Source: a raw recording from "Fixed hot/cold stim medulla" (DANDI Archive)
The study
Live larval zebrafish are imaged while the water flowing past them is warmed and cooled, to ask how medulla neurons represent hot and cold.

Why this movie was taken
Optical planes through the hindbrain were recorded one after another, each during its own run of the same temperature sequence. This is plane index 7 of fish 90 (5 days post fertilisation, nac -/-; Elavl3-H2B:GCaMP6s), aimed at the medulla; neighbouring regions may be included. The indicator sits in neuronal nuclei: each small spot is a nucleus, brighter when its neuron is active. One grey panel, 0.893 µm per pixel, 171 frames, 0-1068 s. Approximate temperatures: 24.8 °C at 0 s; 18.6 at 77 s; 25.1 at 102 s; 24.1 at 136 s; 30.7 at 161 s; 28.8 at 194 s; about 34 at 214-226 s; near 32.5 at 249-322 s; near 18 at 411-498 s; near 25 at 541-626 s; near 32.5 at 661-732 s; 25.5 falling to 24.5 at 808-866 s; near 18 at 920-970 s; near 29 at 1006-1021 s; 25.2 at 1050 s; 30.2 at 1068 s. Each frame averages 15 raw frames (6.3 s), hiding faster events; smoothed, fixed contrast, no motion or bleaching correction. Focus may drift; speckle is photon noise. The recording was not chosen for its content and may be uneventful.

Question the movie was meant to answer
Does the fluorescence of nuclei in this plane change with water temperature, and if so, which nuclei, where and when?

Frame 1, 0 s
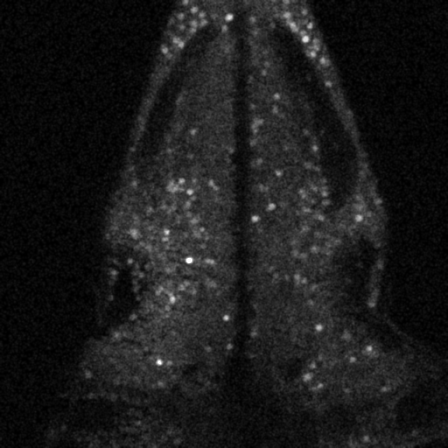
The hindbrain of a 5-day-old zebrafish is cut here in an optical plane, with two halves either side of a nucleus-poor midline; the tissue narrows toward what is probably the spinal end and broadens toward the probable rostral end. Neuronal nuclei scatter through both halves and pack into lateral bands near the narrow end, while the dark lateral strips are probably fibre-rich neuropil or spaces with few labelled neurons.

In other larval zebrafish work, trigeminal sensory neurons carry temperature signals from the head into the hindbrain. There, some neurons track warmth or cold and others respond to the change itself, and the circuit adjusts swimming. When a neuron fires, calcium enters the cell and reaches its nucleus, where H2B:GCaMP6s brightens and then fades over seconds. The experiment asks which nuclei follow warming, cooling, absolute temperature or none of these.

At 24.8 °C, before the large swings, most neurons look dim and a minority bright. The brightest lie singly in both halves, with looser clusters in the lateral medulla and the lateral bands. Bright nuclei may be spontaneously active, rich in indicator or unhealthy; one frame cannot separate these. This is therefore a baseline, with no thermal response yet shown.

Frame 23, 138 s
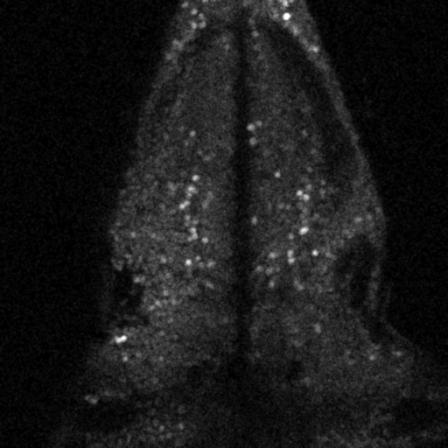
Cooling recruits a lateral population of hindbrain neurons, strongly on one side. Beside the rostral dark pocket, a few nuclei brighten by 44 s, and dozens are bright at 69-82 s, as the water nears 18.6 °C. Fewer nuclei brighten in the opposite rostrolateral hindbrain. The cluster fades by 94 s and is near baseline at 113 s, after the water has returned to about 25 °C. This fits cold-driven calcium entry, perhaps relayed from trigeminal afferents, but a swim attempt could also recruit these cells, and one cooling cannot separate the two. The one-sidedness probably comes from a tilted plane: in a recording of another plane in this fish, the same cooling brightened clusters on both sides, more strongly on the opposite one.

The response is broader than this cluster, because scattered medial and column neurons on both sides also brighten weakly around 75-82 s. The tissue pattern shifts slightly and reversibly at the same time, so changing depth may exaggerate these gains.

Other neurons do not follow this course. A pair at the lateral edge of the same side stays bright through 138 s, while longitudinal columns in both halves, probably repeated hindbrain cell groups, remain faintly visible from 25 s onward. The columns appeared as the tissue outline changed, so a focus shift may have revealed them.

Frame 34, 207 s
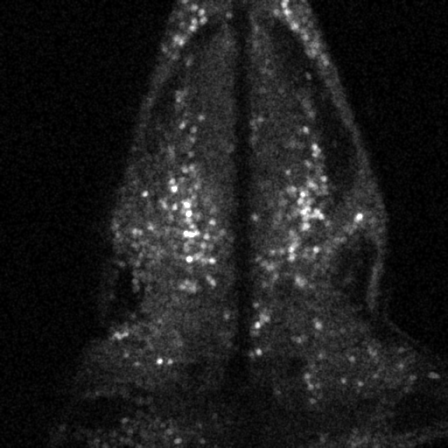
Warming probably recruits the paired longitudinal columns of medulla neurons, with activity rising together on both sides. The columns are still dim at 151 s, stand out by 157 s and are strongly bright by 163 s, as the water reaches about 30.7 °C. The tissue is displaced slightly around 157 s, probably by a movement, so motor drive or a small focus step could contribute. Several bright nuclei nevertheless match ones faintly visible at 138 s, so calcium entry explains the rise better than a focus shift alone.

The columns stay active through the small cooling to 28.8 °C, which favours a response to sustained warmth over one to warming alone, though slow nuclear calcium decay or ongoing motor activity could also prolong it. Other neurons join later: caudal lateral bands brighten gradually, and a small rostral group beside the midline, on one side, appears from about 182 s and is strong by 207 s. These may be slower or higher-threshold cells.

The large cold-associated rostrolateral cluster does not return as a group, and the persistently bright lateral pair dims, so the warm response is not a general brightening.

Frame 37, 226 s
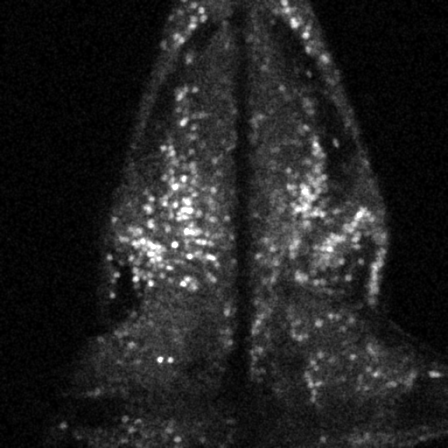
Near 34 °C, lateral hindbrain neurons on both sides probably join the warm-active columns. On one side, a diagonal band caudal to the rostral dark pocket strengthens from 214 s. On the other, dim lateral nuclei begin to rise by 214-220 s, and dozens are bright at 226 s. Cells between the columns and the midline also start to brighten by 220 s. The columns and caudal bands remain active throughout, so this adds to the earlier response.

The fish probably moved around 220 s, when nuclei blur across the plane. Some later appear streaked, and the rostral group beside the midline looks different at 226 s, so a focus shift probably exaggerates the gain. The gradual start before the blur still favours calcium entry. Strong heat may recruit these cells directly, or they may belong to a swim or escape response; heat evokes vigorous swimming in other larval zebrafish work.

This lateral group borders the patch that brightened during cooling but lies mostly caudal to it, and few of the cold-responsive nuclei clearly brighten here. The heat and cold responses may therefore involve largely different neighbouring neurons.

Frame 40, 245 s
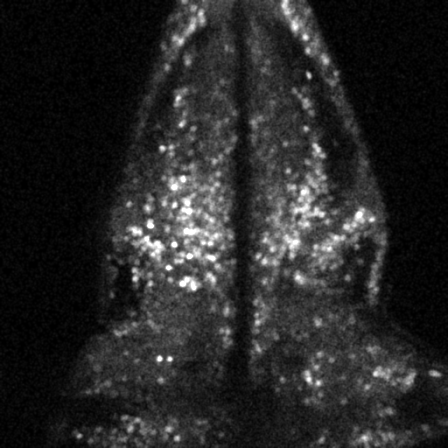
Activity builds toward the midline from the warm-active columns, recruiting more medial hindbrain neurons on both sides. Nuclei between each column and the midline are brighter at 232 s, peak at about 239 s and are still bright at 245 s, more densely on the side whose lateral cells joined late. Their rise had begun by 220 s along with the lateral cells, so they reach their peak a little later rather than starting later, as the water eases from 34 toward 32.5 °C. Slow integration or nuclear calcium build-up would give this lag, and continuing motor activity after the presumed movement near 220 s could also recruit them. Many bright column nuclei keep their positions, which argues against a wholly new focal plane, but a small depth shift could still reveal some medial cells.

On the late-joining side, the lateral nuclei around the dark pocket thin only slightly by 245 s, so their response outlasts the heat peak. The columns and the opposite diagonal band persist. Rostral groups also look brighter at 245 s, but the tissue outline there has changed, so that gain is less secure.

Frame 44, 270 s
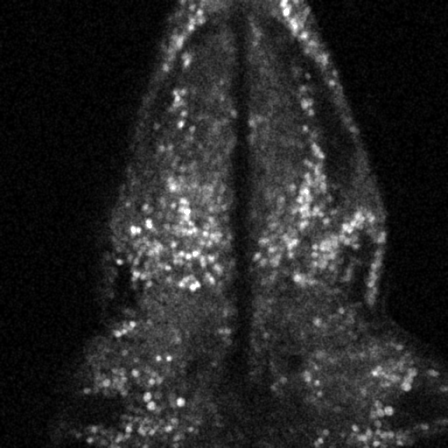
Under sustained warmth near 32.5 °C, the warm-active medulla neurons keep firing or retain nuclear calcium, but part of the recently recruited population is probably relaxing. On the late-joining side, many column and medial nuclei dim gradually from 245 to 270 s, while the clump at the column's rostral end stays bright. On the opposite side, the column and the diagonal band hold their activity. Persistence well after the 34 °C peak and the presumed movement fits a tonic warm signal in some cells, and the decline of others fits adaptation or recovery from peak heat or motor activity.

Rostral to the medulla columns, nuclei flanking the midline fade on both sides by 264-270 s, as large, round nuclei come into view more laterally and rostrally, beginning around 258 s. The surrounding tissue pattern changes with them, so a slow depth shift or tilt probably explains much of this exchange. It may also contribute to the medial dimming, so neither change can be assigned to calcium alone.

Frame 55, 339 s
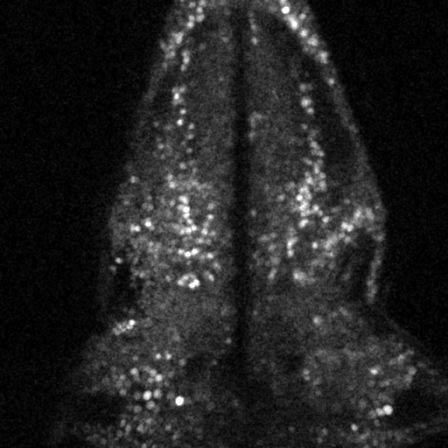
The warm-recruited medulla network holds a plateau for most of this warm period, then begins to thin, separating persistent from less persistent neurons. From 270 to about 314 s, near 32.5 °C, columns, medial cells and the diagonal band stay bright on both sides, so the earlier dimming on the late-joining side did not continue as steady adaptation. By 327 s, and more clearly at 339 s, some medial and lateral nuclei have faded on both sides. The columns, their caudal extensions and the compact rostral clump remain bright.

The fade begins as the water starts to cool, at about 322 s, so loss of warm drive may explain it, although the water is still warm at 339 s and adaptation or declining motor drive remains possible. Cells that stay bright may have lower thresholds, slower calcium decay or high baseline fluorescence.

The group of large rostrolateral nuclei that came into view earlier also dims from its peak near 283-289 s, during steady warmth, but a few cells remain bright; slow focus drift may contribute there.

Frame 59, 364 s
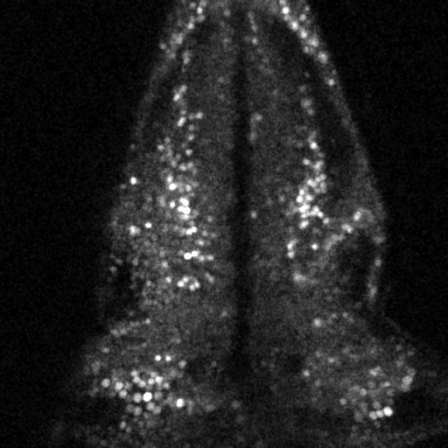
The fish probably moved around 352 s, when nuclei blur across the plane, and two groups of neurons then gained activity while medial cells quietened. Little had changed by 346 s. By 358 s, and more strongly at 364 s, the column on the late-joining side shows more bright nuclei along its middle and caudal stretch, and large rostrolateral nuclei on that side brighten together. The opposite rostrolateral group gains less.

Motor-related drive after the movement could recruit these cells. So could the cooling that has been under way since about 322 s. Several bright rostrolateral nuclei keep their places while neighbours brighten, favouring calcium entry, although the fading of the most rostral small nuclei suggests some depth shift.

Medial cells on the side opposite the late-joining column fade further, while both columns' cores and a thinned diagonal band persist. The column gain is brief and follows a displacement, so a change of focus could explain it, and it does not by itself rule out warmth coding. Both columns are still strongly active well into the cooling, so their calcium lags the falling temperature.

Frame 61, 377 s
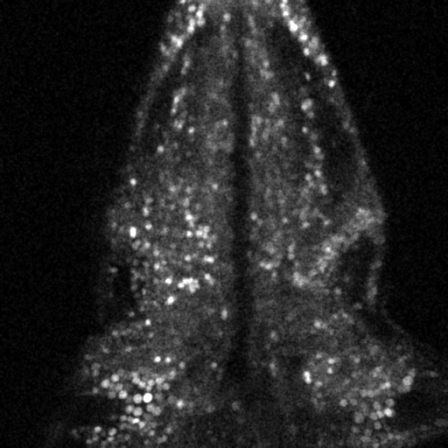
Both warm-active columns look much weaker after another probable movement, which displaces the tissue around 371 s. They dim by 371 s and more by 377 s, most completely opposite the late-joining side, where a dense cluster shrinks to a thin, faint string. The abrupt loss coincides with a change in the surrounding tissue pattern, so a depth shift probably explains much of it. Many fading nuclei keep their places at 371 s, so falling calcium may add to it as the water cools toward 18 °C and warm drive wanes.

On the late-joining side, the rostral clump and nearby medial cells stay bright, while nuclei beside the dark pocket become clearer. The opposite diagonal band broadens, and the caudal lateral bands brighten. These could include cold-recruited cells, but new nuclei also appear rostrally and beside the midline, again suggesting displacement.

The large rostrolateral neurons keep brightening across this interval, most strongly on the late-joining side. Their continued rise while the column signal falls shows that the whole plane is not simply losing fluorescence, and it fits drive that grows as the water cools or after movement.

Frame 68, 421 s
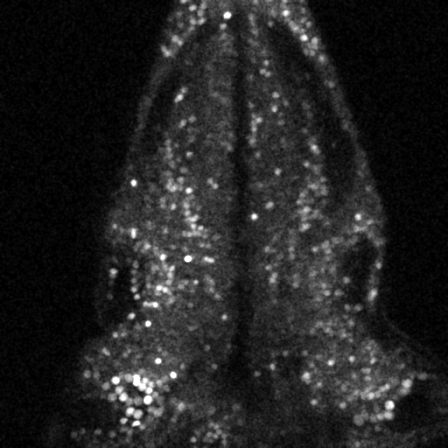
Neurons of the warm-active columns stay partly active even though the water is cooling to about 18 °C. After their weak appearance at 377 s, both columns are clearer at 383-390 s, thin again at 402-408 s and are a little more distinct at 421 s. Most of their nuclei remain detectable throughout, at roughly two thirds or less of the warm plateau. Recovery without rewarming fits a partial return of focus, with slow drift behind the smaller changes. The remaining brightness in cold water suggests that column activity, or its nuclear calcium, outlasts the warmth.

Warm drive is probably being lost all the same. The compact rostral clump on the late-joining side dims from 396 s and has largely gone by 421 s, and both columns are dimmer at 421 s than at 390 s.

Meanwhile, nuclei between that clump and the dark pocket form a brighter patch by 408-421 s, and small nuclei in the opposite rostrolateral hindbrain become more distinct. These may be cold-recruited neurons in territory that brightened in the first cooling, but changing depth leaves this tentative. The large rostrolateral neurons reach their brightest now, at about 415-421 s, just as the cooling ends.

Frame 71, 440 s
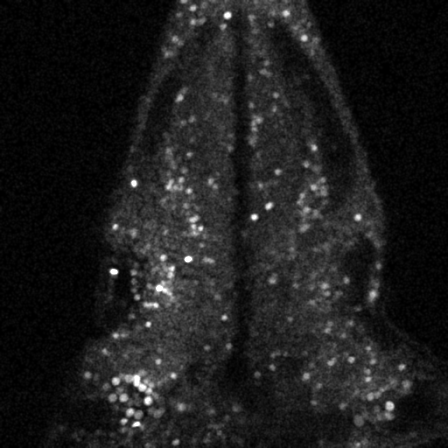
Held near 18 °C, the hindbrain is settling into sparser activity, with most neurons losing nuclear calcium over about 20 s while a compact cold-associated core stays on. The caudal lateral bands, medial cells, parts of both columns and many small rostrolateral nuclei opposite the late-joining side dim progressively. The tissue outline and many nuclear positions hold, so this fits calcium decay, although slow drift could remove some cells.

Within the patch beside the dark pocket on the late-joining side, many nuclei fade, including much of the row lining the pocket, but about a dozen central nuclei hold their signal or gain. One of them brightens by 427 s and stays bright. Another cell, at the pocket's outer edge, brightens steadily to 440 s, and one near the opposite midline also gains.

The patch therefore probably contains two kinds of cell: many that responded to the cooling itself, adapted or were driven by movement, and a core that cold continues to drive. Spontaneous activity in a few of these cells remains possible. The remaining column cores show that bright nuclei need not mean current warmth.

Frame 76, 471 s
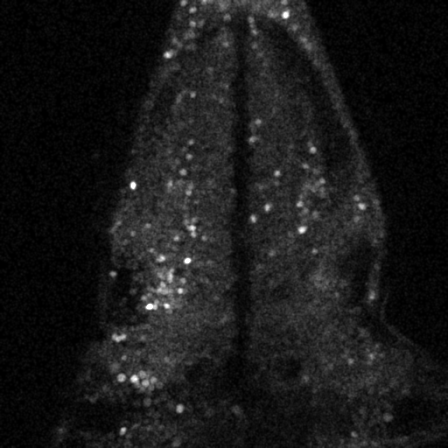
Held near 18 °C, most of the hindbrain keeps moving toward sparse activity, while a compact cold-associated core beside the dark pocket is still driven. On the late-joining side, this patch is at its brightest around 446-459 s and only then dims, remaining the densest activity in the medulla at 471 s. Persistence through about a minute of steady cold favours a sustained cold signal in some of its cells, with later adaptation.

The large rostrolateral neurons fade on both sides, mostly by 459 s, and both columns thin gradually. Part of this is probably nuclear calcium still falling after the earlier activity, but the row of nuclei lining the dark pocket and many small rostral nuclei vanish together as the tissue pattern shifts, so slow depth drift probably contributes substantially.

Within the patch, activity seems to change hands. The brightest central nucleus fades after 459 s, while a pair at the patch's rostral edge brightens by 452-459 s and one of them remains bright. Across the midline, a nucleus at the column's rostral end also gains. The pocket-edge cell dims abruptly at 471 s and the opposite midline cell fades too, so these two may have been spontaneously active or moved out of focus.

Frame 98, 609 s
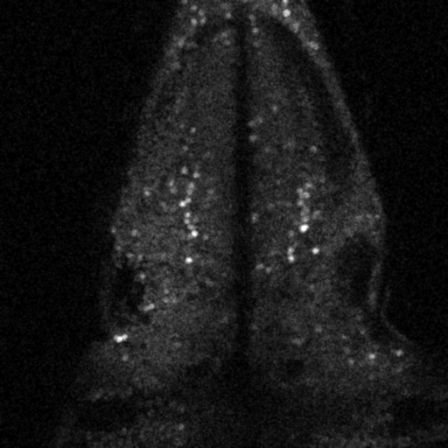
Rewarming from about 18 to 25 °C withdraws cold-associated drive from the patch beside the dark pocket on the late-joining side. Several patch neurons are still bright at 496-509 s, only faint ones remain at 515 s, and the patch has gone by 534-540 s. Its cells thus outlast the whole cold hold at declining brightness and switch off as the water passes about 20-22 °C, which favours a cold signal that partly adapts over a response to cooling alone, although which nuclei are brightest still changes. The large rostrolateral nuclei fade too, and many cells look different at 540 s, so a depth shift contributes. At 609 s, several landmark nuclei are back in place yet the patch is only weakly visible, which favours lower calcium.

Both columns then strengthen together, sparsely by 584 s and clearly by 609 s, while the water holds near 25 °C. The gain is modest, about half their earlier warm level, but it shows that some column cells do not need 30 °C warmth to be bright. Release from cold, slow integration of the rewarming or motor drive could explain the rise, as could partial return of focus.

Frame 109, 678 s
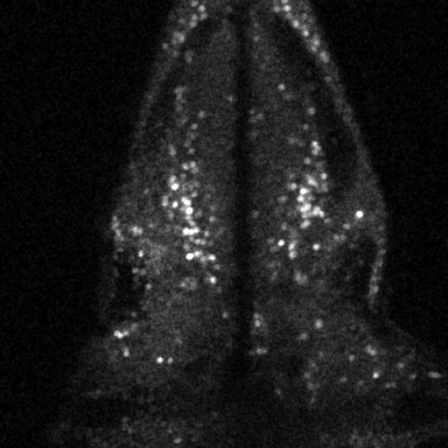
Renewed warming recruits the paired medulla columns again, so their first warm response probably was temperature-related rather than a single motor episode. The modest column activity at 25 °C wanes by 641 s. Many of the same nuclei then brighten together on both sides by 653 s and more strongly by 666 s, reaching half their rise near 655 s as the water passes about 31 °C, close to the temperature at which they rose before. Their matching positions and the steady build-up favour calcium entry over a new focal plane.

Recruitment spreads outward from the column cores: rostral and caudal column cells and a few lateral nuclei join by 666 s, then the caudal lateral bands, more diagonal-band cells and a small rostral midline group by 678 s. This resembles the first warming and fits higher-threshold or downstream neurons, though changing tissue outlines suggest a depth shift helps reveal the later cells. Meanwhile, the remnant beside the dark pocket on the late-joining side disappears, consistent with losing cold drive.

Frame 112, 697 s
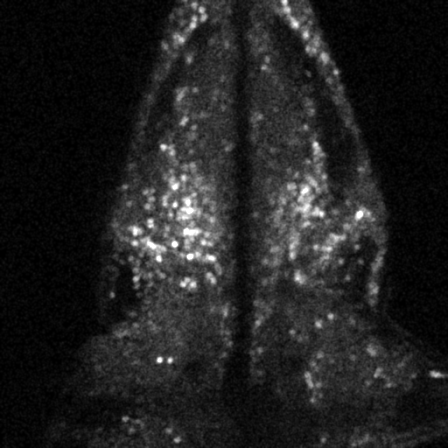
Sustained warmth near 32.5 °C probably recruits the lateral hindbrain neurons and the medial ones, again after the columns. On the late-joining side, nuclei caudal to and lining the dark pocket are faint at 685 s, numerous by 691 s and bright by 697 s. Medial cells rise over the same seconds and stand out at 697 s, more distinctly on this side, and the opposite diagonal band strengthens.

The columns were already active from 653 s, so a delay of about 30-40 s suggests slow integration or recurrent recruitment downstream of them; gathering motor drive could do the same. Lateral and medial cells are too close in time to be placed in order. Because the lateral cells now join near 32.5 °C, they do not need the 34 °C reached in the first warm period.

Fixed column landmarks and the gradual lateral rise favour calcium entry. Between 691 and 697 s, though, rostral nuclei exchange and the opposite column looks smeared, so movement or a depth shift probably exaggerates the lateral and medial gains.

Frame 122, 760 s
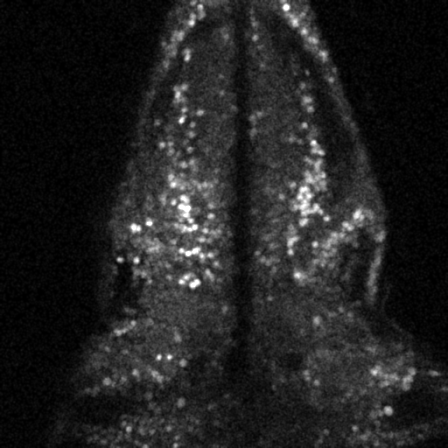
Late in the warm period, the medulla network thins to its persistent core, much as it did from 327 to 339 s. On the late-joining side, the lateral nuclei caudal to the dark pocket are strong at 710 s, already softer at 716 s and mostly dim by 760 s, leaving a few bright cells. Medial cells there fade more slowly, mainly after 741 s. Both column cores and the compact rostral clump stay bright. The lateral loss begins while the water is still near 32.5 °C, which favours adaptation or ending motor drive; cooling after 732 s may add to the later loss.

The fish probably moved around 729 s, when nuclei blur across the plane. Afterwards the opposite column and diagonal band look stronger, and caudal column cells stand out on both sides. Rostral nuclei beside the midline also give way to more lateral ones, as at 258-270 s. This recurring exchange suggests a repeated tissue displacement linked to warmth or movement, so these gains may be partly focus.

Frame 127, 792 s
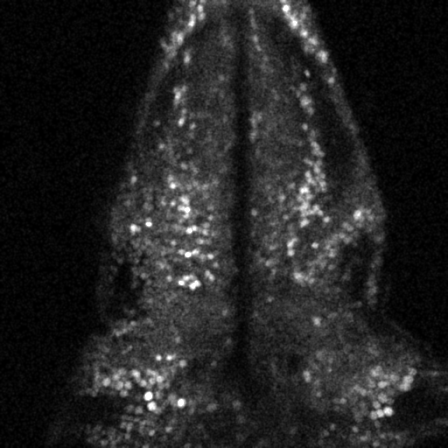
Large rostrolateral neurons on both sides are probably recruited as the water cools out of the warm period, with a movement possibly adding to it. A few brighten from about 760-766 s, before the presumed movement around 779 s, when nuclei blur across the plane. By 785 s many more rostrolateral nuclei are bright, most densely on the late-joining side, and they remain so at 792 s. Nearby landmark nuclei keep their places, so calcium entry probably contributes, although a depth shift may reveal others.

The same group brightened from 358 s, also while the water cooled out of warmth. The repetition, together with a rise that starts before the blur, favours cooling from heat over the movement alone, but the two causes still coincide. It cannot be a simple cold signal, because this group stayed dim when the water first cooled from 25 to 18.6 °C, unless it lay outside the plane then.

Two nuclei at the dark pocket's edge fade by 773 s. Both columns look weak in the blur at 779 s and have recovered by 785-792 s, so they are still active as the water cools toward the 25.5 °C recorded at 808 s. The compact rostral clump persists.

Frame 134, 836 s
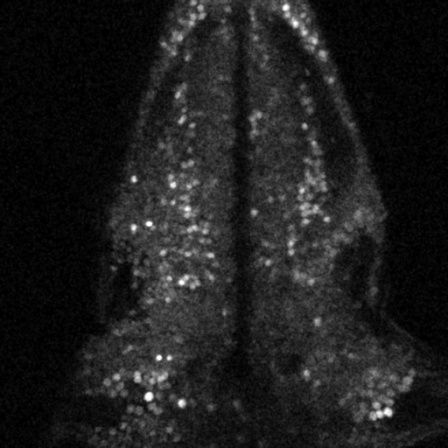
The warm-active medulla columns are losing nuclear calcium with a lag after the water has cooled to about 25 °C. Both columns are still strong at 798-804 s and, after a brief disturbance at 810-817 s, again at 823 s. They then dim together from 829 to 836 s, while many nuclei keep their places and fade, as does the compact rostral clump. This fits waning warm drive, with slow nuclear calcium decay or network persistence prolonging it. The brief appearance of other nuclei at 817 s suggests a depth shift, which may also contribute.

The diagonal band fades too. The rostrolateral population, brightest at about 798-804 s as the cooling ends, thins most clearly on the late-joining side after 817 s, leaving a few persistently bright neurons. Its decline at near-steady temperature fits a fading movement- or cooling-evoked response. One neuron at the lateral edge of the late-joining side brightens by 823 s and stays bright, against the general trend.

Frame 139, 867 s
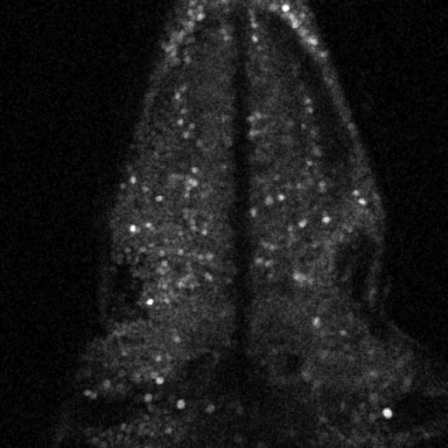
The warm-active medulla columns lose most of their visible activity as the water settles near 24.5 °C, leaving scattered active neurons instead of two dense columns. Most column nuclei are still bright at 842 s and soften by 848 s. Both columns then fall sharply by 854 s, the dense one opposite the late-joining side nearly vanishing, and neither recovers by 867 s. The first, gradual phase fits falling nuclear calcium. The 854 s step is abrupt for slow nuclear GCaMP6s, and the background cells change with it, so a depth shift probably hides some cells that are still active, although several medial landmark nuclei keep their places.

The compact rostral clump dims steadily, and the large rostrolateral neurons fade on both sides to a few cells, supporting a transient response to movement or cooling.

A few neurons go the other way. One beside the dark pocket on the late-joining side flickers from 848 s and is bright at 867 s, and a lateral pair opposite becomes distinct by then. Spontaneous firing, slight cooling or focus could explain these.

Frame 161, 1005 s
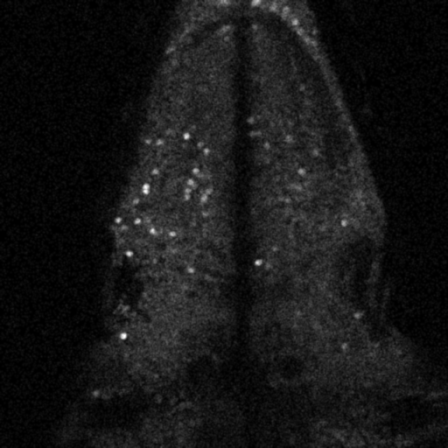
Renewed cooling strongly recruits neurons beside the dark pocket on the late-joining side, making this strong support for a cold-driven population. The patch is modest at 892 s, contains many bright nuclei by 911 s and is densest at 923-936 s, as the water goes from about 24.5 to 18 °C. Many of the nuclei are the same ones that were bright in the two earlier cold periods. Rostrolateral neurons on both sides also brighten by 936 s, more weakly opposite. The patch is dimmer from 942 s, with the water still near 18 °C, and about half its nuclei remain visible until rewarming begins. Nearly all have gone by 986-992 s, as the water passes about 22 °C. This favours a cold response that partly adapts, although movement-related drive remains possible.

Both columns become more visible by 936 s, most clearly the one opposite the late-joining side, which persists through 980 s. The tissue pattern shifts gradually over the same period, so focus probably reveals cells that had been hidden, and bright column nuclei need not mean current warmth.

By 1005 s, near 29 °C, different lateral nuclei are bright on the late-joining side. The tissue pattern has changed again, so a depth shift prevents attributing this exchange to rewarming alone.

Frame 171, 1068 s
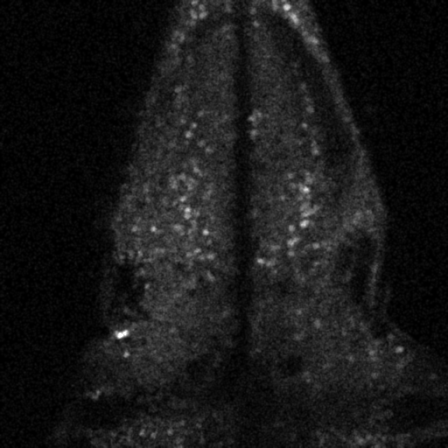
Brief warming to 29 °C recruits the warm-active medulla neurons only weakly. The tissue is displaced strongly around 1005-1011 s, and column nuclei then multiply on both sides to 1018 s, more on the late-joining side, where medial cells also join. Most nuclei that were bright in the two stronger warm periods nevertheless stay dim, even though some landmarks have returned. A peak below about 30 °C may be too mild or too brief to drive them, or focus may hide them.

As the water cools toward 25.2 °C, that side's column thins after 1043 s, while a few nuclei lining and just rostromedial to the dark pocket appear at 1037 s, are most distinct at 1049 s and have mostly gone by 1068 s. They are few and much fainter than the cold-driven patch, so a response to mild cooling is possible but weakly supported, and movement or focus could also reveal them.

By 1068 s, at 30.2 °C, the opposite column strengthens sharply, consistent with renewed warm drive, but the late-joining column gains less, so a tilt or depth shift probably contributes to this one-sided gain. A bright pair at the rostrolateral edge persists from 1018 s through both temperature changes, so it does not simply report temperature.

